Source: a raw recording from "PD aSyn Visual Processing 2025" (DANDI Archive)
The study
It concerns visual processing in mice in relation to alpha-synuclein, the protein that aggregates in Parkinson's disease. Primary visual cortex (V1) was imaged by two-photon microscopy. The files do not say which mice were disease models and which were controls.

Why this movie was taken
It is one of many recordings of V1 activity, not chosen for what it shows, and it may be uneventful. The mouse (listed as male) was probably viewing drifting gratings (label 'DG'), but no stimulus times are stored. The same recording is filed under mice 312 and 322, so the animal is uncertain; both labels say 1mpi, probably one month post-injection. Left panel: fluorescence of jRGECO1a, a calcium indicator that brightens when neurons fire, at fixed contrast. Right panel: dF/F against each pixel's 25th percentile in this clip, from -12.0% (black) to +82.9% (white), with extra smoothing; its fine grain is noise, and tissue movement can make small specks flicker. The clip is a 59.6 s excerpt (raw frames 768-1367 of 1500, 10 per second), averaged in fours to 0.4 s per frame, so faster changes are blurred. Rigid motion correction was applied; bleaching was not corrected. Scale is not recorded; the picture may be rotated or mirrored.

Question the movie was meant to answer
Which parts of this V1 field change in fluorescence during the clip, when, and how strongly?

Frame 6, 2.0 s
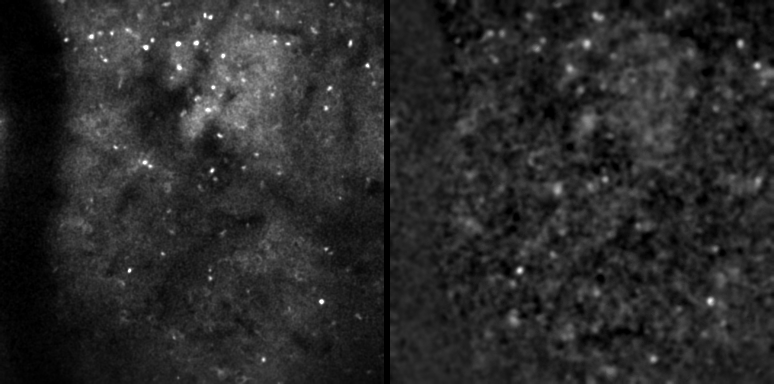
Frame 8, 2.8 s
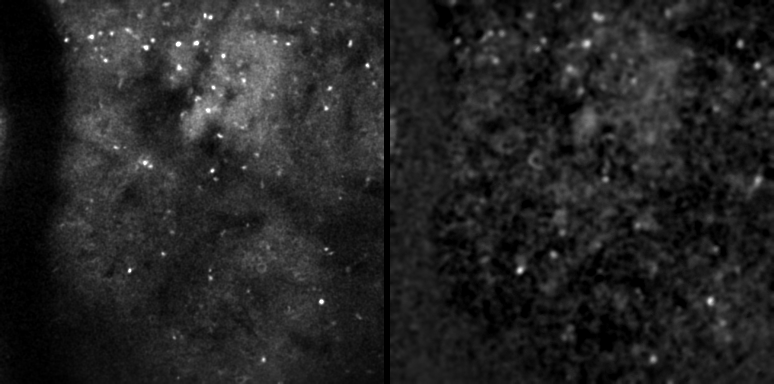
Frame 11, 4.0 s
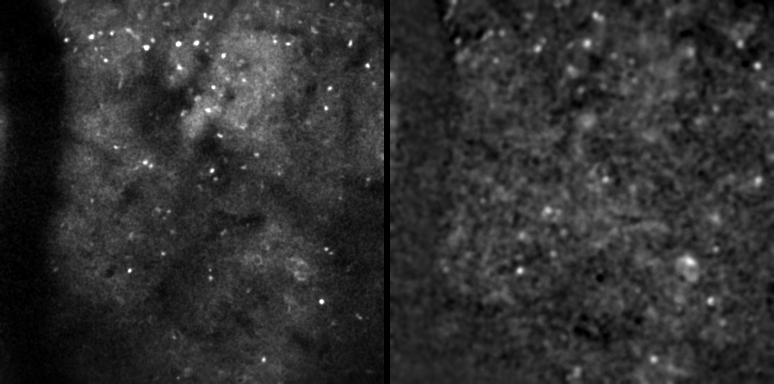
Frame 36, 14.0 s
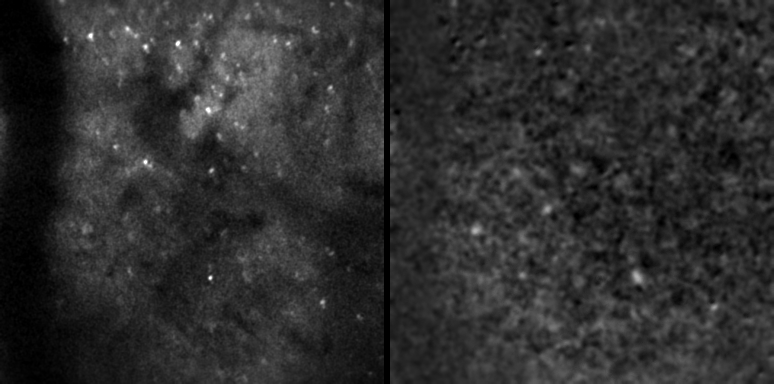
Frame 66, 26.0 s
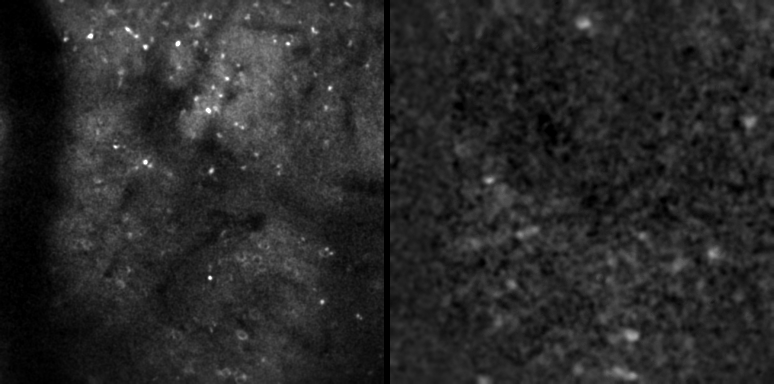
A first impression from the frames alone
The same cells return after 16 or 32 s, hinting at a hidden ordered stimulus sequence above the 4 s beat. Seen: the lower-field soma near the margin and the kymograph cell share 1.2, 17.2, 25.2 and 33.2 s. The deeper soma is bright at about 13.2, 29.2 and 45.6 s. A second margin soma is bright at 25.2 and 57.2-57.6 s. Many gaps are close to 16 or 32 s, that is 4 or 8 beats. Established: orientation-tuned V1 cells often respond to both directions along one axis. Inference: eight directions shown in fixed 45-degree order every 4 s would repeat an orientation each 16 s and a direction each 32 s. If so, tuning might be partly recoverable without stimulus times. Extra responses at 25.2 and 36-37.2 s do not fit a pure 16 s cycle, few repeats exist, and the cells were picked after looking.

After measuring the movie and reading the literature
Visual cortex activity repeats after 32 seconds
In one minute of unlabelled mouse visual-cortex imaging, the pattern of active cells at each 4-second beat resembles the pattern eight beats (32 s) later in all 7 pairs available, as a fixed cycle of eight stimuli would give, while the suggested 16-second repeat is clean in only one cell.

The two decisive tests, the full 1500-frame recording and a stimulus log, could not be run. The 32 s repeat also failed to appear securely in either other movie (0 of 2). What follows concerns one 60 s clip.

Visual cortex cells prefer certain gratings, so a stimulus set shown repeatedly in one order should bring the same cells back after each round. The first reader suspected this from a few cells that returned after 16 or 32 s.

The field brightens every 3.95-3.96 s. The named cells are real, but only the deeper soma returns cleanly every 16 s, at about 13.4, 29.5 and 45.5 s. The lower margin cell fires at seven beats and then nearly stops, the kymograph cell is weak at 17.2 s, and the second margin soma has extra responses.

I found cells automatically and compared their joint pattern across 15 beats. Patterns eight beats apart are alike in 7 of 7 pairs (mean 0.35; p = 0.0006 against the best of any lag), and matching the second round to the first is right in 6 of 7 beats. Eighteen of 42 ROIs repeat best at eight beats, against about six by shuffling, so it is a substantial minority and not every cell. It survives removing the named cells, thinning neighbours and using only the first 48 s. Static specks do not show it.

It is weaker by other measures: whole-period windows without detrending give p about 0.1, a blind grid gives p = 0.017 for eight beats and 0.23 for any lag, and one uncorrected profile that includes static specks peaks higher at 40 s. Averaging in fours, rigid correction and excerpting cannot create a 32 s period, and no repeated-frame signature exists; the excerpt does limit the evidence to under two cycles.

The 16 s claim is not supported: 3 of 11 four-beat pairs are positive and 3 of 42 ROIs prefer it. Yet synthetic partners were reliably detected only when about half the cells had them, so consecutive 45-degree steps are unsupported rather than excluded.

Inference: a fixed eight-condition cycle, about 0.8. Stimulus locking, the nature of the conditions and their order are untested, and running could not be checked. The dataset's paper was not found. The nearest paper opened, PMC8397766, used an ordered, repeated grating sequence; PMC6448874 randomised eight directions. What is left as new is only this clip's likely hidden cycle: ordinary visual physiology, useful for restoring missing stimulus information.

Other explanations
1. Chance or selection by eye: about 0.05 for the 32 s repeat (max-lag p about 0.0006; holds without named cells). Likely for the 16 s claim, which rests on one clean cell.
2. Arousal, running or focus rhythm near 32 s: about 0.06. The peak is narrow and individual beats are matched, and puncta are negative. No behaviour data, so running is untested.
3. Spliced frames, averaging or motion correction: about 0.01; no noise peak at 80 frames, and averaging in fours cannot create a 32 s period.
4. Randomised grating order agreeing by luck: about 0.04; consistent matching at exactly lag 8 in 7 of 7 pairs is unlikely under shuffled blocks.
5. Spontaneous recurring ensembles: about 0.04; would not explain the common beat.
6. Within the leading explanation: eight contrasts or spatial frequencies, or directions in a fixed shuffled order, cannot be separated from directions in 45-degree order.

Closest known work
Nearest, opened in passages: PMC8397766: mouse V1 two-photon, 12 grating directions in order, 2 s on and 4 s gray, 8 repeats. Same: fixed repeated sequence and selective responses. Differs: 12 conditions, 72 s cycle, GCaMP6s, stimulus known.
PMC6448874, opened in passages: eight directions at 45 degrees, 3 s on and 5 s gray, pseudo-random, anaesthetised.
PMC6181368, opened in passages: Thy1-jRGECO1a mice, V1 responses tuned among eight directions, anaesthetised.
PMC8643497 and PMC12058711: not opened, search openings only: alpha-synuclein mice, nothing seen on stimulus sequence.
Left as new: only the inferred eight-beat cycle in this unlabelled recording, not a new property of cortex.

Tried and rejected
A 16 s population repeat: not found, with limited sensitivity. Timing: the lag-8 effect is strong in windows starting 0.8 and 1.6 s into each frame-counted 4 s period, weak at 0 s (uncorrected p 0.021, corrected 0.12, held-out 4 of 7), absent at 2.4 and 3.2 s. Cross-phase matrix: off-diagonals too weak to order the conditions, and no consistent ordering seen across movies. A 44 s peak in rec_16219870: not significant (p = 0.14). Earlier draft gave 19 ROIs best at lag 8; the matched-null version gives 18. Not possible here: the full 1500 frames and the stimulus log.

